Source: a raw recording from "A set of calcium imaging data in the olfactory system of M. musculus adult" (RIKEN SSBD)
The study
Two-photon GCaMP calcium imaging at several levels of the living adult mouse olfactory system, comparing activity during nasal airflow and during odors at several dilutions.

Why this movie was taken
It is one trial of a concentration series that includes ethyl hexanoate, amyl acetate and blank trials; it was not chosen for what it shows and may be uneventful. The mouse is tracheotomized, with artificial sniffing, one cycle per 0.6 s (inferred). The indicator is GCaMP3 in olfactory bulb mitral/tufted cells (dendrites in glomeruli, inferred). Odor: ethyl hexanoate 1:8100 (inferred from the file label). Stimulus times are not recorded; onset near 55 s is inferred from sampled trials of the series. Both panels show the same 445 x 24 µm strip, 0.66 µm per displayed pixel. Top: fluorescence, lightly smoothed. Bottom: dF/F against the mean of 48-53 s, blurred 4 µm: black no change, red +30%, yellow +80%, white +150% or more, blue -25%, cyan -50%. There are 206 frames 0.107 s apart, each the mean of 3 scans, from 48.0 to 69.9 s of a 73 s recording. Motion and bleaching are not corrected; detector offset is not subtracted.

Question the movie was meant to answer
Does fluorescence in the strip change around the inferred odor time or with the sniff cycle, and if so where, when and in which direction?

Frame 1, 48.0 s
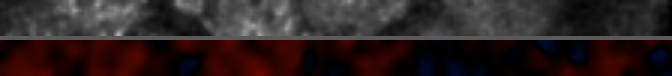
The strip crosses several glomeruli of the olfactory bulb, where mitral and tufted cells spread their apical dendritic tufts. GCaMP3 in these dendrites gives the mottled neuropil patches, and the dimmer gaps between them are probably periglomerular cell bodies, which lack the indicator, and vessels. In the mouse, sensory neurons expressing one odorant receptor converge on a given glomerulus and release glutamate onto these tufts; depolarization and spikes then let calcium in, while periglomerular and short-axon cells restrain both the input and the tufts. Many sensory neurons also respond to airflow pressure, so even clean air can drive glomeruli in step with the sniff. Because the tracheotomy separates breathing from nasal flow, the pump sets that rhythm, about one cycle per 0.6 s. The trial asks whether dilute ethyl hexanoate, expected near 55 s, adds excitation, suppresses activity or reshapes this rhythm.

For now the dendrites are near rest, before the inferred odor time. Calcium signal sits slightly above the baseline mean, well under 30%, across much of the neuropil on one side of the strip, with weak scattered dips on the other. That could be an airflow-driven phase of the sniff, spontaneous activity, or noise and slow drift; one frame cannot separate them.

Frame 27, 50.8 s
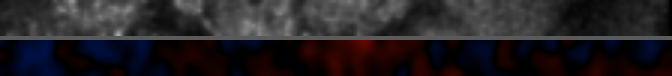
Before odor, the glomeruli are not silent: calcium in their mitral/tufted tufts rises and falls about every 0.6 s, the inferred sniff cycle, by roughly 5-10% around baseline. The nearer neighbour and the third glomerulus move almost together, peaking near 48.5, 49.1, 49.7, 50.2 and 50.9 s, while the end glomerulus peaks 0.1-0.2 s after them. At 48.4 s the end glomerulus is therefore below baseline while its two neighbours are above it, and by 49.8 s it is raised as they fade. These changes fill whole glomeruli and stop near their borders, which makes pixel noise or slow drift less likely than shared input to each glomerulus's tufts. Airflow-driven receptor input with a glomerulus-specific phase would explain both the rhythm and the lag.

At 49.0 s one small spot at the dim gap before the fourth glomerulus brightens by just under 20% and is gone 0.1 s later, perhaps a brief event in a single cell or dendrite, or noise. No sustained change has developed.

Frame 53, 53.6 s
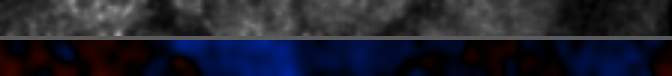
Still before the inferred odor time, the tufts keep following the sniff. The nearer neighbour and the third glomerulus peak together at about 50.9, 51.5, 52.1, 52.7 and 53.2 s, and the end glomerulus follows 0.1-0.2 s later at 51.1, 51.6, 52.3, 52.8 and 53.5 s. Hence at 51.2 s calcium is raised in the end glomerulus while its two neighbours are already below baseline, and by 53.6 s, four cycles later, the same arrangement has returned. The swings stay within about 10% of baseline, and their steady 0.6 s spacing strengthens the earlier airflow explanation without proving it.

Glomeruli sharing one airflow could peak at different phases if their receptor neurons differ in sensitivity or latency, or if local inhibition delays some tufts. The body of the fourth glomerulus hardly changes, perhaps because it is weakly driven. Focus shifts in time with the pump remain possible, although one shared shift would more easily give in-phase or opposite changes than a lag. The drop at 53.6 s fits this cycling, not a new suppression.

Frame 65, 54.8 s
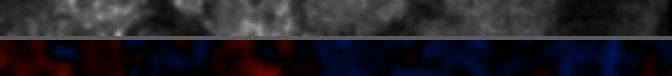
The mitral/tufted tufts are still cycling at the sniff rate. The end glomerulus is highest near 53.5, 54.1 and 54.8 s, at or just above baseline, and about 6-7% below it at 53.8 and 54.4 s. The third glomerulus peaks near 53.9 and 54.5 s, more than a third of a cycle ahead, so the two look nearly opposite. This further supports the phase-shifted airflow rhythm suggested earlier.

Both rise and fall smoothly by only about 10% within each cycle. Changes this small and gradual are within what GCaMP3 can follow, so they need no tissue movement to explain them, though a small pump-linked contribution cannot be excluded.

The glomerulus between them, which has been moving with the third, now breaks the pattern. It is about 10% below baseline at 53.6 and 54.2 s but about 3% above it at the matching phase, 54.8 s, while the third is not. This might be the first odor-driven input or a phase shift, but it is small and has not yet lasted, so no odor response is established.

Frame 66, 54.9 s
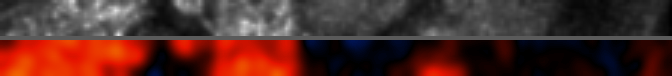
Mitral/tufted tufts in selected glomeruli have abruptly taken up calcium, the first change well beyond the airflow rhythm. Within 0.1 s the end glomerulus and its nearer neighbour go from weakly raised to roughly 30% above baseline, reaching about 40% in places, and the small patch between them reaches about 25%. Their texture brightens in place, and the signal stops sharply at the third glomerulus, which stays at or just below baseline, so tissue movement is an unlikely cause.

This timing fits the inferred odor onset. Ethyl hexanoate probably activates the receptors feeding these glomeruli, and a synchronous glutamate volley, perhaps amplified by coupling among sister tufts, makes them fire together. The nearer neighbour's odd rise at 54.8 s now looks more like the leading edge of this response than a phase shift.

A spot at the near edge of the fourth glomerulus also rises by 20-30%, perhaps a separate dendrite or a partly sampled glomerulus. Whether the activity lasts or follows the sniff is not yet known.

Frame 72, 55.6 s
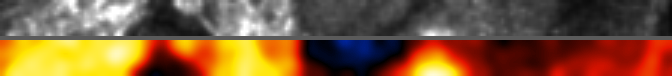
The odor response now builds with each sniff. In the end glomerulus, mitral/tufted calcium reaches about 80% above baseline by 55.2 s, eases to about 67% at 55.4 s and climbs to 90% by 55.6 s. The spot at the near edge of the fourth glomerulus follows the same course and ends near 100%, so a second glutamate volley, one sniff after the first, probably adds to calcium not yet cleared. The nearer neighbour rises more slowly, to about 75%, with almost no dip, perhaps from slower receptor recruitment or sustained depolarization.

The third glomerulus stays 2-5% below baseline throughout, missing the peaks its earlier rhythm predicted near 55.0 and 55.6 s. It is therefore likely suppressed. Short-axon and periglomerular inhibition recruited by its active neighbours could do this, but elsewhere in the mouse bulb, suppressed tuft calcium nearly always came with reduced glutamate input (PMC8059884), so weaker receptor input is at least as plausible.

Beyond the fourth glomerulus, the dim tissue rises to about 8% with the first volley and 20-25% with the second. A blank trial shows a similar rise here at this time, so it probably reflects altered airflow or a trace contaminant as the stimulus line switches, not ethyl hexanoate.

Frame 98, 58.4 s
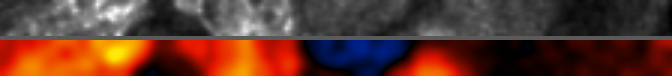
The odor response has passed its peak and is weakening, though mitral/tufted tufts are still strongly activated and fire once per sniff. Calcium in the end glomerulus peaks at about 98% above baseline at 55.7 s, then at 88, 83, 77 and 72% in the next four sniffs; its troughs, near 56.0, 56.6, 57.2, 57.8 and 58.4 s, sink from 64% to 46%. The nearer neighbour declines more, from about 84% to 40%. Receptor adaptation, presynaptic inhibition or a fading odor supply could explain this; the stimulus offset is unknown.

The fourth-glomerulus spot rises and falls with the end glomerulus in every 0.6 s cycle, as repeated glutamate volleys would produce. The neighbour has the same timing but only a small ripple on a smooth decline, so its drive or calcium is better sustained within each cycle.

The third glomerulus stays 4-8% below baseline and its rhythm shrinks to about 1%, whereas in a blank trial it keeps cycling. That strengthens the case for odor-linked suppression, though its source remains unproven. The far-end tissue pulses with the sniff and is simply at a trough at 58.4 s; the blank shows a similar response there.

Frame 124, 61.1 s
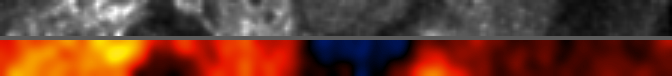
Odor-driven activity keeps weakening, but it still rides on the sniff rhythm. Mitral/tufted calcium in the end glomerulus peaks at about 71% above baseline at 58.7 s, then at 66, 62, 59 and 54% in successive sniffs up to 61.1 s, and its troughs sink from 40% to 30%. Its neighbour falls from about 48% to 35%. The high level at 61.1 s is therefore a sniff-timed volley on a declining response; receptor adaptation, presynaptic inhibition or fading odor could all cause the decline.

The neighbour still swings less than the end glomerulus, in keeping with more sustained drive. The far-end tissue rises with every sniff, peaking near 20% at 58.6, 59.2, 59.8 and 60.4 s; a blank trial shows this too, so it need not be odor driven.

The third glomerulus stays suppressed, about 5-9% below baseline, yet its dip is slightly shallower when the active glomeruli are high. That argues against inhibition simply tracking their calcium within each sniff; slower inhibition, residual airflow input, scattered light or pump-linked focus shifts would fit.

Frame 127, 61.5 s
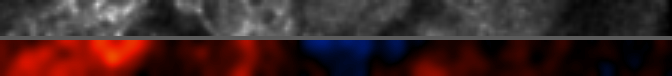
Excitation is draining from all the responding glomeruli at once, with no new volley visible. Mitral/tufted calcium in the end glomerulus falls steadily from roughly 54% to 22% above baseline in 0.3 s, below its last sniff trough of 30%, and the fourth-glomerulus spot falls from about 40% to 13%. The far-end tissue returns close to baseline. More than halving over this time fits GCaMP3 reporting calcium clearance with little fresh glutamate input.

The nearer neighbour falls from about 33% to 9%, furthest on the side facing the third glomerulus, while a central band of dendrites holds on longer. This weakens the earlier idea that its drive is sustained within each sniff. The odor may have ended, but less than one inferred cycle has passed, so an unusually deep trough between sniffs remains possible; a missing rise near 61.7 s would favour offset.

The third glomerulus stays suppressed, dipping to about 8% below baseline and back to 5% within its usual small swing, so its suppression has neither clearly deepened nor lifted.

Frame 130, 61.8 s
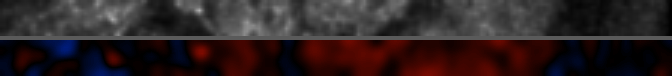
The odor drive has probably ended, and the suppressed glomerulus is released as excitation disappears. The end glomerulus shows no new volley near 61.7 s; its mitral/tufted calcium instead falls from about 22% above baseline to just below baseline, with some parts already clearly lower. That favors odor offset over an ordinary sniff trough. The fall, halving in a little over 0.1 s, is about as fast as GCaMP3 releases calcium (half-time near 0.13 s at body temperature, PMC4630588), so it needs no tissue movement.

The third glomerulus flips from about 5% below to 7% above baseline within 0.1 s, reaches about 13% at 61.7 s and eases slightly. Its tufts brighten within its own borders, as expected of renewed calcium entry, and this peak falls where its pre-odor rhythm would have placed it, a whole number of sniffs later. Airflow input that gets through again, as inhibition lifts or receptor neurons are freed from the odor, would explain this; rebound firing is another possibility. The fourth glomerulus and the nearer neighbour stay weakly raised.

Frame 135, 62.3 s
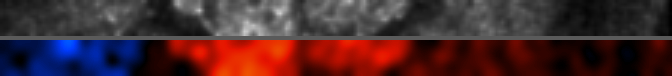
A strong volley arrives in a pattern the odor did not produce, so this looks like a post-odor response rather than returning odor drive. By 62.0 s the tufts in the nearer neighbour have sunk to about 6% below baseline and those of the third glomerulus to baseline. By 62.2 s both abruptly gain calcium, and by 62.3 s they reach roughly 33% and 24% above it. The small patch beside the neighbour joins them at about 20%. Tuft texture brightens in place within sharp borders, arguing against movement alone.

The end glomerulus, strongly excited by the odor, instead sinks clearly below baseline, to about -10%. Receptor adaptation, after-hyperpolarization or lingering inhibition could cause this.

The pair's volley comes about 0.6 s after the third's peak at 61.7 s, consistent with sniff-timed airflow input. Its size far exceeds the pre-odor rhythm, so rebound excitability or lifted inhibition probably amplifies it, though lingering odor remains possible. A blank trial shows no such volley here, so a pressure change at the end of the stimulus is an unlikely cause. The fourth glomerulus and far-end tissue stay only weakly raised.

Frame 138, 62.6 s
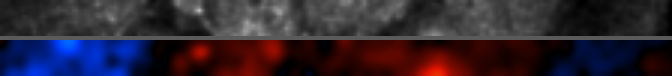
The post-odor volley is brief, and the glomeruli switch off in sequence. Mitral/tufted calcium in the third glomerulus falls first, from 24% to 17% above baseline at 62.4 s while the nearer neighbour stays just above 30%. The neighbour then drops to about 9% by 62.6 s. Such a fall implies that glutamate input stopped abruptly, probably as this sniff's volley ended and local inhibition cut in; at 0.2-0.3 s it is within GCaMP3's decay.

The end glomerulus stays suppressed and deepens slightly to about -15%, missing a full cycle of excitation, so adaptation or lasting inhibition fits better than a sniff trough.

The spot at the near edge of the fourth glomerulus rises steadily from 62.4 s to about 23%, up to a third above baseline at its center, as the others fade. Before odor it peaked with the third glomerulus, and during odor it tracked the end glomerulus; now it parts from both, suggesting separate input or a changed response phase. The tissue barely shifts in the plane, so drift into view is unlikely, though focus is unknown. The far-end tissue slips slightly below baseline.

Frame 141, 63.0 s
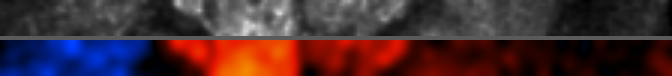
The post-odor volley repeats, so the glomeruli that have just fallen are driven again one sniff later. Mitral/tufted tufts in the nearer neighbour regain calcium to about 18% above baseline at 62.7 s, jump to 36% at 62.8 s and reach about 42% by 63.0 s, over 50% in places and more than in the first volley. The third glomerulus and the small patch beside the neighbour jump with it; the third levels off near 20%. This comes about 0.6 s after the 62.2-62.3 s volley, so that response was one beat of a rhythm. Recurrence favours airflow input onto tufts left unusually excitable, or residual odor, over a single rebound or pressure transient at offset.

The end glomerulus stays near -15% through another whole cycle, strengthening the case for lasting adaptation or inhibition.

The spot at the near edge of the fourth glomerulus fades from about 21% to 12% as the pair rises, so it probably fires at another phase, unless pump-linked focus changes affect it. The far-end tissue returns to about baseline.

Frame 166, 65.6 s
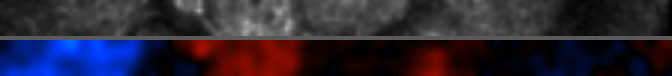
Airflow-timed excitation persists several seconds after the probable odor offset, first building and then easing, while the glomeruli recover at different rates. In the nearer neighbour, mitral/tufted calcium peaks at about 45% above baseline at 63.6 s, 48% at 64.1 s, 44% at 64.8 s and 37% at 65.3 s, with troughs of 14-19% between sniffs; the low at 65.6 s is one of these. A response that grows over several sniffs fits slowly lifting inhibition or building excitability, or stronger receptor input, better than a single rebound.

The third glomerulus, driven at the same phase, falls from about 21% to 11% at its peaks, so its release from suppression seems to be wearing off.

The end glomerulus remains about 14-18% below baseline at every phase. Its rhythm has shrunk to about 1%, a fifth of its pre-odor size, consistent with lasting adaptation or inhibition, though local focus drift could contribute to the dip.

The fourth-glomerulus spot alternates with the neighbour, peaking about half a cycle after it at 63.9, 64.5 and 65.1 s. That regular alternation supports sniff-linked input at another phase, with pump-linked focus change still possible.

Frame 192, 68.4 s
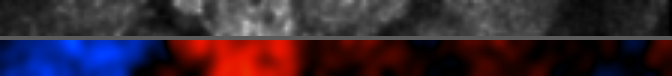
Sniff-timed excitation continues more than six seconds after the probable odor offset, but it is waning. In the nearer neighbour, mitral/tufted calcium peaks at about 37% above baseline at 66.0 s, 32% at 66.6 and 67.1 s, and 27-28% at 67.8 and 68.3 s, with troughs of 6-9% between them. These repeated peaks support airflow-driven input to tufts that remain unusually responsive but are slowly returning toward their earlier state. The small patch beside it follows.

The third glomerulus now swings weakly around baseline, about 7-10% above it with the neighbour and 1-3% below it between later sniffs, so its release from suppression has largely passed.

The end glomerulus stays about 15-20% below baseline. Its remaining ripple, about 1%, follows the neighbour's timing rather than its own earlier, later phase, so scattered light from the neighbour may explain it as well as weak airflow input beneath lasting adaptation or inhibition.

The fourth-glomerulus spot peaks at 66.3, 66.8, 67.4 and 68.1 s, about half a cycle after the neighbour each time, so the two still alternate.

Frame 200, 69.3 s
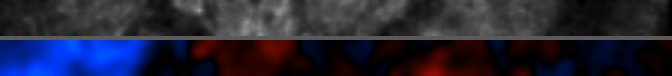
The airflow rhythm passes through another full cycle. In the nearer neighbour, mitral/tufted calcium falls from about 26% above baseline at 68.4 s to 6% at 68.7 s, climbs to about 29% by 68.9 s, and sinks again to 6% at 69.3 s. The two lows lie about 0.6 s apart, and the fast rise with a slower fall fits one glutamate volley per sniff followed by calcium clearance. This peak about equals the last, so the tufts stay responsive seven seconds after the probable odor offset.

The third glomerulus follows weakly, around baseline. The fourth-glomerulus spot does the reverse, about 7-11% above baseline at 68.7 and 69.3 s and near baseline at 68.9 s, consistent with input half a cycle later, though a pump-linked focus change could also fit.

The end glomerulus stays 17-21% below baseline, barely shallower at the neighbour's peak. Lasting adaptation or inhibition remains likely, with focus drift unexcluded.

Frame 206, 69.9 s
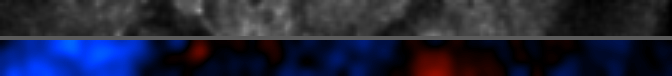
Another airflow-timed volley passes through the mitral/tufted tufts, and the nearer neighbour then drops back to its pre-odor baseline. Its calcium rises only slightly by 69.4 s, jumps to about 23% above baseline at 69.5 s, holds at 69.6 s and drains to baseline or just below by 69.9 s. This peak follows the last by about 0.6 s, so the sniff rhythm repeats. It is lower than the peaks of the preceding seconds and its trough is deeper, so the after-response is probably waning. GCaMP3 can follow a fall of this speed, so movement is not needed to explain it.

The small patch follows the neighbour, and the third glomerulus does so weakly, dipping about 6% below baseline at the end. The fourth-glomerulus spot falls as they rise and returns to about 13% by 69.9 s, again about half a cycle later.

The end glomerulus stays about 20% below baseline with little modulation. Eight seconds after probable offset, this strongly odor-excited glomerulus has not recovered. A blank trial shows no comparable dip and its rhythm continues there, so bleaching alone is an unlikely cause; odor-linked adaptation or inhibition fits better, though focus drift in this trial may contribute.

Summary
Mitral/tufted cells spread dendritic tufts in glomeruli, each receiving glutamate from sensory neurons of one receptor type; GCaMP3 reports the calcium that follows. Before 54.8 s, all three nearest glomeruli oscillated by 5-10% at 0.6 s per cycle, the neighbour and third together and the end glomerulus about 0.2 s later, consistent with airflow-driven input. At 54.9 s, the end glomerulus, its nearer neighbour and a spot at the near edge of the fourth jumped by about 20-35%. The end glomerulus reached nearly 100% at 55.7 s, then declined with a peak in every sniff, while the third stayed 4-9% below baseline and nearly lost its rhythm. At 61.5-61.8 s excitation drained and the third switched above baseline, suggesting odor offset. From 62.2 s the neighbour fired sniff-timed volleys that grew to about 48% at 64.1 s and waned to about 23% by 69.5 s, joined by the third, whose share faded by about 68 s. The end glomerulus sank to about 20% below baseline by 69.9 s and nearly lost its rhythm, probably through adaptation or inhibition.

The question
Yes for both, with limits on cause. At the inferred odor time, between 54.8 and 54.9 s, calcium rises in the end glomerulus, its neighbour and the fourth-glomerulus spot, but falls or stays low in the third. The directions change near 61.6-62.3 s: the end glomerulus goes low while the neighbour and third go high. A blank trial of the same strip shows none of these large changes, and a 1:900 trial repeats them, so odor is the likely cause. The far-end tissue is the exception: it rises about as much in the blank, probably through altered airflow or a trace contaminant, and the spot also rises slightly there. Sniff-cycle modulation is visible throughout: about 5-7% before odor, about 14% in the end glomerulus during odor, and up to about 15% in the neighbour afterwards. The tissue hardly shifts in the plane, but without recorded valve or pump times or a focus control, a neural origin of every sniff-timed change is not proven.

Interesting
First, the neighbour's tufts respond about twice as strongly to sniffs after the odor as before, building over four sniffs; the blank shows no increase. This could be lifted inhibition, rebound excitability or residual odor. I am fairly sure of the increase, unsure of its cause; measure odor with a photoionization detector, and image receptor-neuron terminals.

Second, the end glomerulus goes from strong excitation to a dip lasting about eight seconds, with its airflow rhythm cut to a fifth. Adaptation, after-hyperpolarization or inhibition could explain it. The dip recurs at 1:900 but not in the blank, so bleaching alone is unlikely; focus drift is not fully excluded. Repeat with a calcium-insensitive reference fluorophore, longer recovery and local GABA-receptor blockade.

Third, the third glomerulus is suppressed during odor and released within about 0.2 s near 61.6 s, inside its own borders; in the blank it keeps cycling. Lateral inhibition through short-axon or periglomerular cells may gate its airflow input, but reduced receptor input would look similar, and in other mouse glomeruli suppressed tuft calcium nearly always came with reduced glutamate (PMC8059884). I am fairly confident of the switch, less of the mechanism; image its receptor terminals, or silence short-axon cells, during repeated trials.

